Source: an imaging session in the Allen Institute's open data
# Inhibitory neurons in visual cortex pulse at rest and favour faint patterns during running

When this mouse sat still and watched a drifting grating, the inhibitory network of its primary visual cortex pulsed about four and a half times a second, clearly enough to count the beats on a single trial. Faster gratings quickened the beat, up to a point, and the first step on the wheel stopped it. During running, the same network did something quite different: two thirds of its cells responded more to faint gratings than to strong ones. The passage between these two modes was lopsided. The network left rest within a second, but needed several seconds of unbroken stillness to return.

## The circuit and the experiment

Inhibitory neurons control the gain and timing of cortical activity. From other work, parvalbumin (PV) cells inhibit the cell bodies of excitatory neurons, and somatostatin (SST) cells inhibit their dendrites as well as other interneurons. Vasoactive intestinal peptide (VIP) cells mainly inhibit SST cells, and neurogliaform cells supply slow, diffuse inhibition near the surface.

In this five-month-old female mouse, the calcium indicator jGCaMP8s was targeted to all inhibitory classes at once. The session followed 417 clearly active cells for about an hour, in eight planes from 42 to 328 µm deep, roughly layer 1 to the bottom of layer 2/3. Activity is given as ΔF/F, the percentage by which fluorescence exceeds its baseline, and changes in it as percentage points. The cells carry no subtype labels here, so every molecular identity offered below is a guess.

The mouse had no task. It saw 1,094 gratings, each drifting for two seconds in one of eight directions, with a second of grey between them. Two blocks varied contrast from 5% to 80% at a drift rate of 1 Hz. Two varied drift rate from 1 to 15 Hz at 80% contrast. Six minutes of grey screen divided the session. The mouse moved for 43% of the time, typically at 8 cm/s, which gave 398 running trials and 479 fully still ones.

The logged stimulus times were 20 seconds early in all four blocks, and the timings here allow for that. The order of contrasts, rates and directions was inferred from the stimulus numbering and the cells' responses.

## Three groups share the work

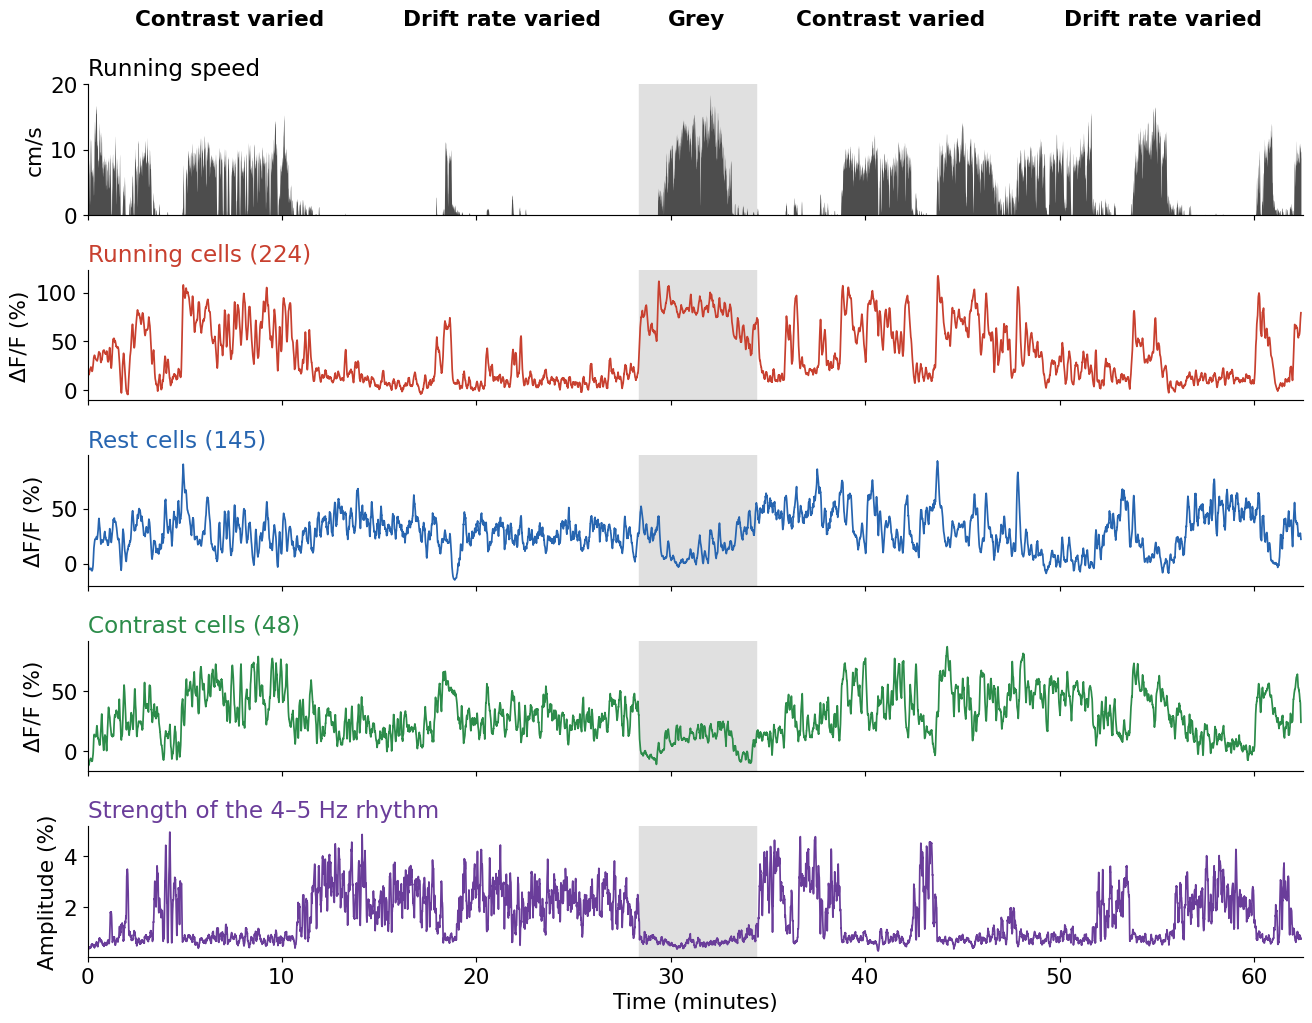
The figure shows the whole session, with the cells sorted into three groups by the similarity of their activity. When the two halves of the session were sorted separately, 94% of cells kept their group.

The largest group, 224 "running cells", was far more active during locomotion, by 39 points on average for the same stimuli. A second group, 145 "rest cells", leaned the other way. They were 14 points less active during running, and about half of them were reliably so. That difference vanished with faint gratings, and about half of it depends on subtracting stray light from the neuropil, the surrounding mesh of inhibitory axons and dendrites. Both groups occurred at every depth, and they shade into each other along a continuum.

The 48 "contrast cells" stood apart. They responded strongly to high-contrast gratings, more so during running, and they lay deep. They made up 19% of the cells below 200 µm but only 3% of those above.

In molecularly identified interneurons, Bugeon and colleagues (2022) found a similar continuum, with PV basket-like cells suppressed by arousal and VIP cells among those most excited. They proposed that different acetylcholine receptors set each cell's position. My guess is that the running cells include VIP and neurogliaform cells, that the rest cells below layer 1 include many PV cells, and that the contrast cells are largely SST cells.

## A rhythm that needs both stillness and a stimulus

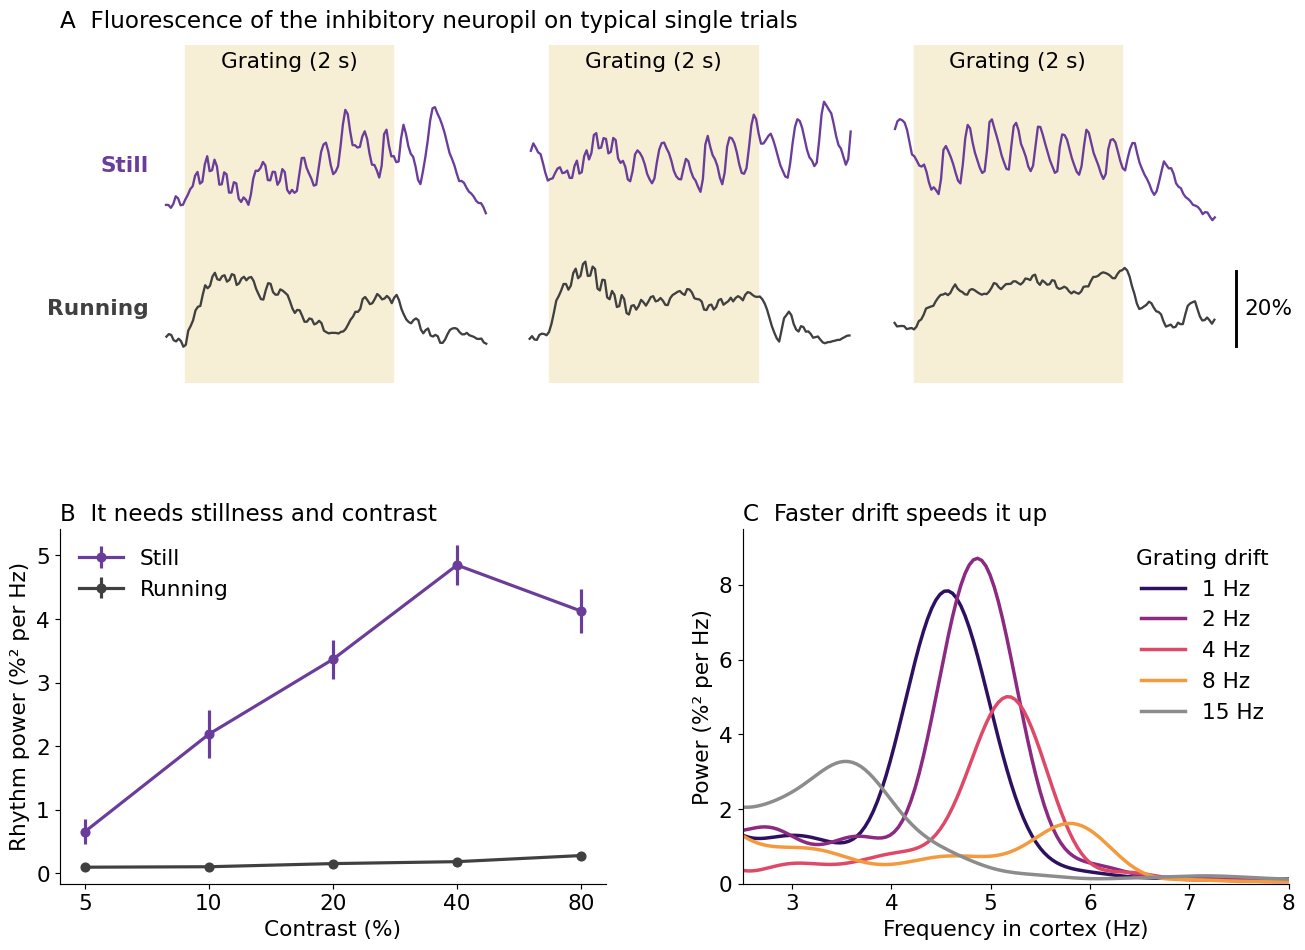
The rhythm was clearest in the neuropil (panel A). Each plane was imaged about 11 times a second, but the planes were staggered in time, so together they sampled the shared signal 43 times a second. The much finer ripple on some traces comes from combining the planes.

Power between 3.3 and 6 Hz was about 15 times greater on still trials than on running trials, and at least 12 times greater within each block. With slow gratings of at least 20% contrast, 96% of still trials were more rhythmic than all but the top twentieth of running trials.

Stillness alone was not enough. Power grew sevenfold between 5% and 40% contrast (panel B). In the 90 seconds that the mouse sat still during the long grey screen, power was about a tenth of its level with gratings.

The rest cells carried the rhythm most clearly. In 57% of them, the cell body's absolute brightness oscillated at least one and a half times as much as the surrounding neuropil's, which stray light cannot explain. No more than a fifth of running cells or contrast cells did so, although the dim contrast cells pulsed about as much as rest cells relative to their own baseline. Among still trials of the same contrast or drift rate, a stronger rhythm went with more activity in rest cells (rank correlation 0.48), but hardly in the other groups (0.10 and 0.00).

Brain movement is an unlikely source. The rhythm appeared when the wheel was stationary, and it depended on what the screen showed. Cell bodies all brightened on the same half of the cycle, whereas a shift in focus should brighten some and dim others.

Visually evoked 3–5 Hz oscillations are known in mouse visual cortex (Einstein and colleagues, 2017), and they have been tied to the loop between thalamus and cortex (Nestvogel and McCormick, 2022). The likeliest reading is that rhythmic volleys in this loop recruit fast local inhibition, much of it from the rest cells. The dependence on state is not always so sharp: a similar 5 Hz rhythm evoked by familiar stimuli can remain strong during movement (discussed by Gao and colleagues, 2021).

## The grating sets the pace but does not keep the beat

The rhythm's frequency rose with the speed of the grating (panel C). It peaked at 4.6 Hz for drift at 1 Hz, 4.9 Hz for drift at 2 Hz and 5.2 Hz for drift at 4 Hz. Drift at 8 Hz left a much weaker peak at 5.8 Hz, dependable only in the average over trials. Two blocks shown half an hour apart gave the same four values to within about 0.1 Hz, and so did the cell bodies. Contrast had a smaller effect of the same kind, raising the frequency from 4.2 Hz at 10% to 4.6 Hz at 80%.

The cells were not simply following the passing bars. An eightfold change in drift rate moved the frequency by only about a quarter, and a 4 Hz grating did not pull the rhythm to 4 Hz. Repeats of the same strong grating started the rhythm at a similar phase, but by 1.5 seconds that agreement had vanished.

This is how an internal oscillator behaves when an input sustains it without timing each beat. One guess is that stronger visual drive depolarises thalamic cells and shortens the pause between their bursts, until bursting fails. Faster drift was not obviously a stronger drive, however, since the cells' responses shrank as the beat quickened. The fastest grating also broke the trend: at 15 Hz only a broad hump near 3.5 Hz remained.

## During running, most interneurons prefer faint gratings

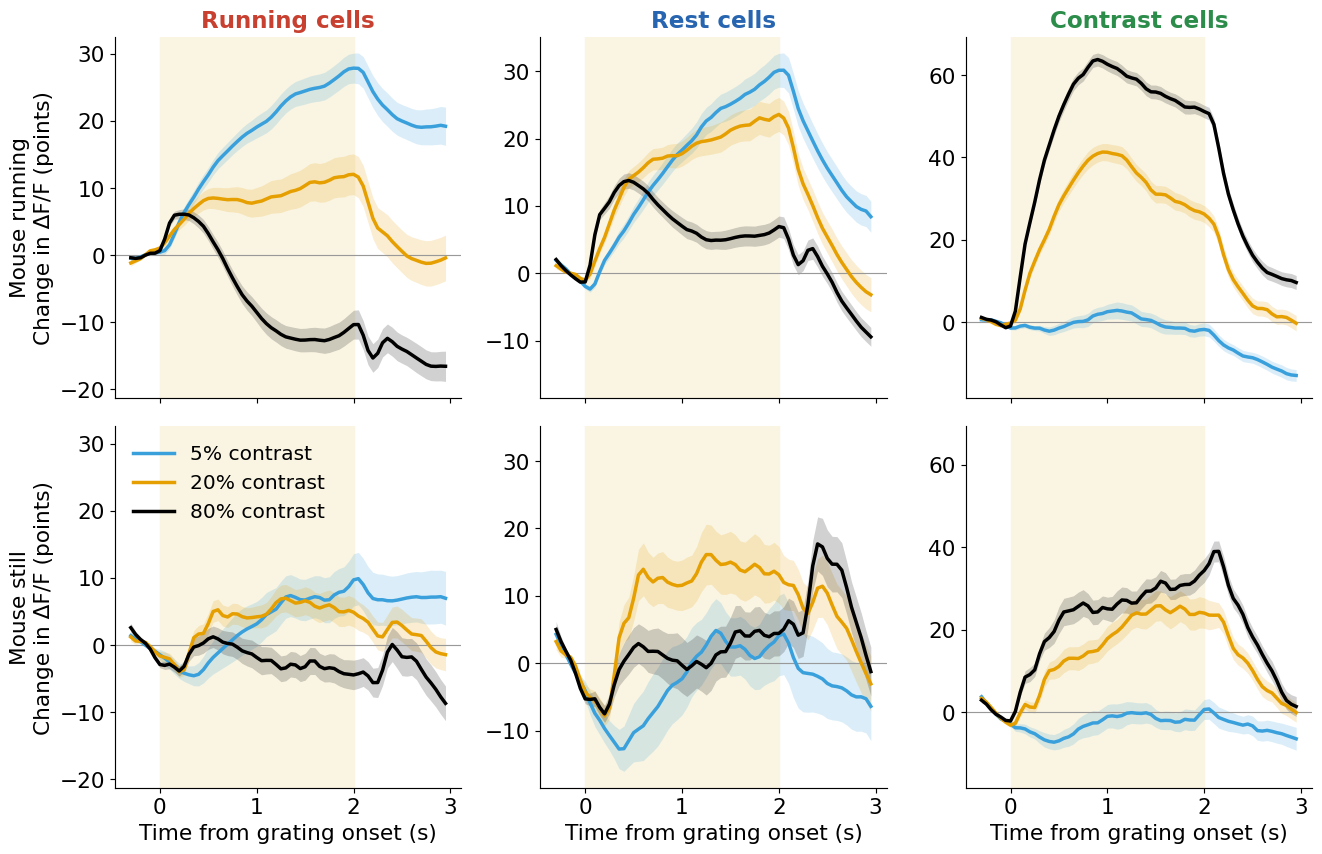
The figure shows each group's mean response to three contrasts, with standard errors across trials. One might expect inhibition to grow with the strength of the input. During running, only 14% of cells responded more as contrast rose, while 67% responded less. Averaged over all cells, a 5% grating raised activity by 19 points and an 80% grating by just 4.

The groups divided the range between them. Running cells rose by 21 points at 5% contrast and fell by 9 at 80%. Contrast cells barely rose for the faintest grating and rose by 57 points for the strongest. Even the rest cells preferred faint gratings while the mouse ran. In the still mouse this preference largely disappeared: only 23% of cells declined with contrast, and the population responded best at 20%.

Measured against ten blank trials during running, the faintest grating excited rest cells by about 30 points but running cells by only 13, because these also climbed when nothing was shown. Their preference owes at least as much to suppression by strong gratings as to excitation by faint ones.

The cells' preferences repeated across the two contrast blocks (correlation 0.94). They were present with or without removal of the neuropil signal, and running speed was similar at all contrasts.

Millman and colleagues (2020) showed that VIP cells favour low contrast and SST cells high contrast, and proposed that mutual inhibition between them sets cortical gain. Here the low-contrast preference covered too many cells to be plausibly confined to VIP cells. Running cells rose for all eight directions, but at 5–10% contrast half did best with one of two neighbouring directions. If the inferred order is right, these lie at or beside the front-to-back motion that VIP cells favoured in that study.

The order of events fits inhibition by the contrast cells. Their extra response to strong gratings was half complete at 0.25 seconds. Running cells first rose and then fell, and their deficit was half complete at about 0.7 seconds, although the slow decay of calcium exaggerates this delay.

One result goes against so simple a circuit. Faster drift also reduced the responses of 71% of cells during running, and of 60% during stillness. In the running mouse, mean activity was about 45% ΔF/F with drift at 1 Hz and 22% at 8 Hz. Yet the contrast cells weakened too. Suppression by fast gratings probably comes from inhibitory cells outside this group, or from a loss of excitation.

## What happens when the gratings end

The end of a slow, strong grating had opposite effects in the two states. In the still mouse, 49% of all cells and 72% of rest cells gave an extra burst, which peaked about 0.4 seconds after the grating vanished. During running only 18% of cells rose, and 60% fell. The burst may be a rebound in the same loop that generates the rhythm. It was not a universal mark of stillness, though: after fast gratings, most cells rebounded in either state.

The end of a whole block had a much larger effect, visible at the left edge of the grey band in the first figure. The wheel was stationary for a minute before the change and nearly a minute after it. Even so, the running cells climbed from 16% to 68% ΔF/F, passing halfway in about 2.5 seconds. That exceeded their average of 58% during running with gratings, though running on the grey screen lifted them further, to 90%. In 79% of them the step was larger than any comparable change elsewhere during stillness. Meanwhile the contrast cells dropped from 33% to baseline, and the rhythm stopped. When gratings resumed and the mouse settled, the running cells fell from 53% to 21%.

So the running cells do not need running. They appear to have a strong standing drive that a stream of gratings holds down, perhaps through the contrast cells, and one-second gaps are too short to release it fully. Surprise at the empty screen could also have aroused the mouse. This change happened only once, and no pupil measurements were available to separate the two explanations.

## The network leaves rest quickly and returns more slowly

The cells gave almost no warning of movement. Across 36 movements that followed at least five seconds of stillness, no group changed its mean activity between two seconds and a tenth of a second before the wheel turned. In the first half second afterwards, contrast cells rose by 21 points and running cells by 14. The rhythm lost about 60% of its amplitude within the first second.

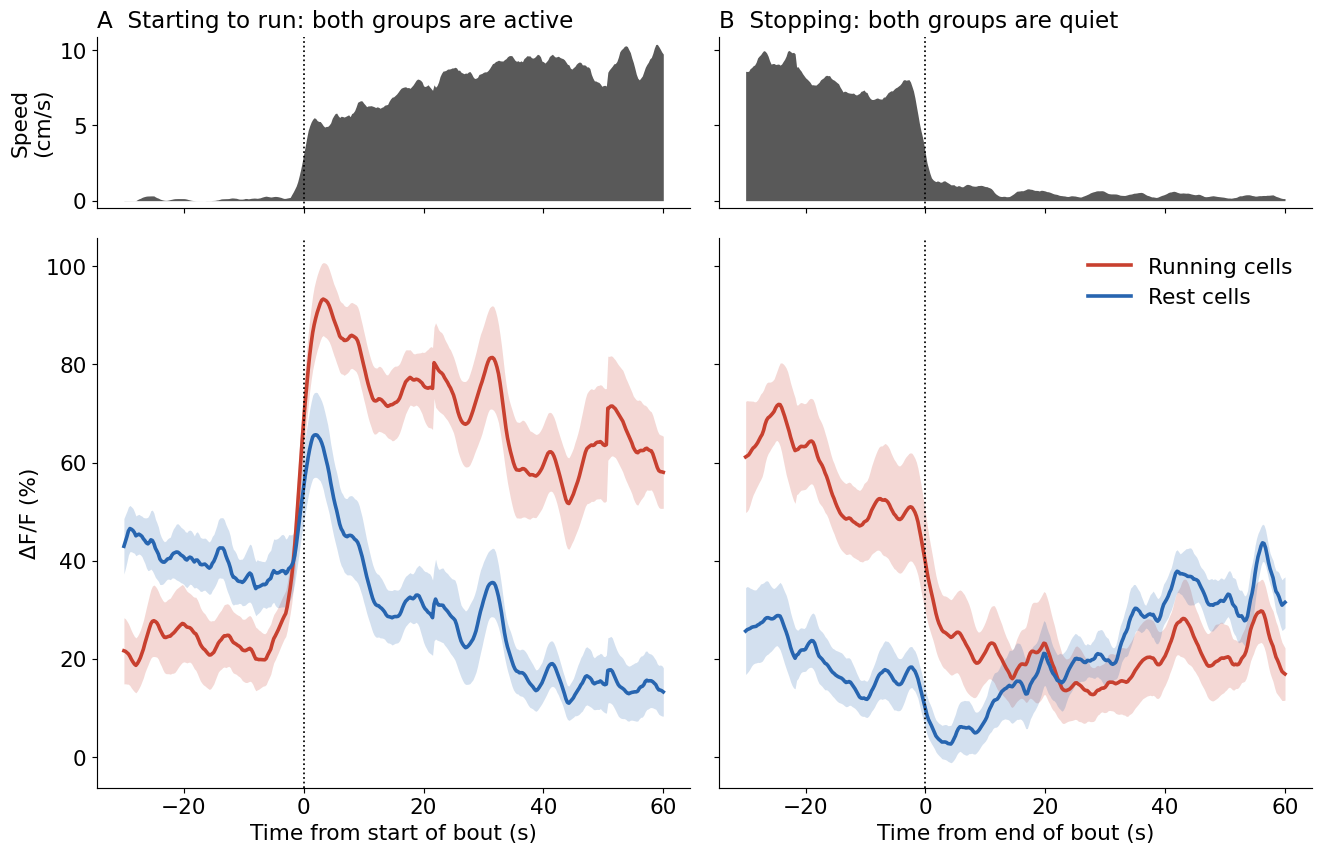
Sustained bouts of running revealed a slower process. The figure averages eight starts and eight stops; the apparent lead before time zero reflects smoothing and the hesitant steps that open a bout. At all eight starts, the rest cells first became more active, rising on average from 41% to 64% ΔF/F, while running cells reached 90%. Only then did the rest cells fade, down to 18% after 30 to 60 seconds in the five longest bouts, even as the mouse sped up. The initial surge was not reliable across the wider set of 36 movements, many of which were brief.

When the mouse stopped, the running cells fell within seconds, but the rest cells did not take over. They averaged 8% over the first 15 seconds and reached 34% only after 45 to 60 seconds, with a rise after all eight stops. Much of this delay belonged to the mouse, which fidgeted for about a quarter of that minute. Timed from the last small movement, the rest cells recovered with a time constant of about 6 seconds (95% interval 5 to 9). Even within that first minute, they were back at their settled level on trials that followed at least eight seconds of unbroken stillness.

The preceding half minute of running helped to predict the cells' activity on held-out stretches of the session. For the typical rest cell it raised the explained variance from 29% to 40%, although movement in the last nine seconds alone gave about two thirds of that gain. Recent running went with lower activity in 98% of rest cells and also in 92% of running cells.

Running thus seems to apply a fast push and a slower brake, with the push dominating in running cells and the brake in rest cells. Cholinergic axons in cortex are known to stay active throughout locomotion and to quieten slowly afterwards (Reimer and colleagues, 2016). Lingering acetylcholine acting on inhibitory receptors is therefore one candidate for the brake, and slow adaptation within the cells is another.

Increased blood volume after running could dim the image and mimic part of this lull. Just after a stop, raw fluorescence was 11% below its level a minute later in rest cells, but only 3% below in the neuropil and 2% in running cells. Uniform dimming cannot account for the whole effect.

## A few cells report running, but direction takes many

Five randomly chosen cells distinguished running from stillness on 88% of held-out trials, and ten cells on 94%. With the behaviour shifted in time, even the whole population reached only 63%.

Grating direction was more thinly spread. For gratings of at least 20% contrast drifting at up to 4 Hz, ten cells identified the correct one of eight directions on 28% of trials, where chance is 12.5%. Forty cells reached 57%, and all 417 reached 92%. Of the 52 remaining errors, 48 had the right orientation but the opposite direction. The contrast cells were the best informed: forty of them reached 82%, against 47% for forty running cells. They may pool input from more similarly tuned excitatory neighbours. The neuropil alone gave 78%, so much of this information is also present in the surrounding processes.

With stimuli and trial numbers matched, direction was read correctly on 95% of running trials and 77% of still trials. The rhythm is an obvious suspect for that loss, since it has been reported to reduce visual responses. The data did not support this. Using all trials to train the readout, still trials with a strong rhythm scored 91% and those with a weak rhythm 88%, no reliable difference. The loss was shared by all three groups: without the contrast cells, accuracy still fell from 93% to 69%.

## What this session suggests

In this one mouse, the screen and the animal's state jointly decided which interneurons were active. A strong grating during running engaged a small, deep, well-tuned group. A faint grating during running engaged most of the others. A strong grating at rest set off rhythmic inhibition that kept its own time. Stillness was itself more than one condition, because the network just after a movement differed from the settled network. Excitatory cells were not recorded, so what each pattern does to the output of the cortex remains open.

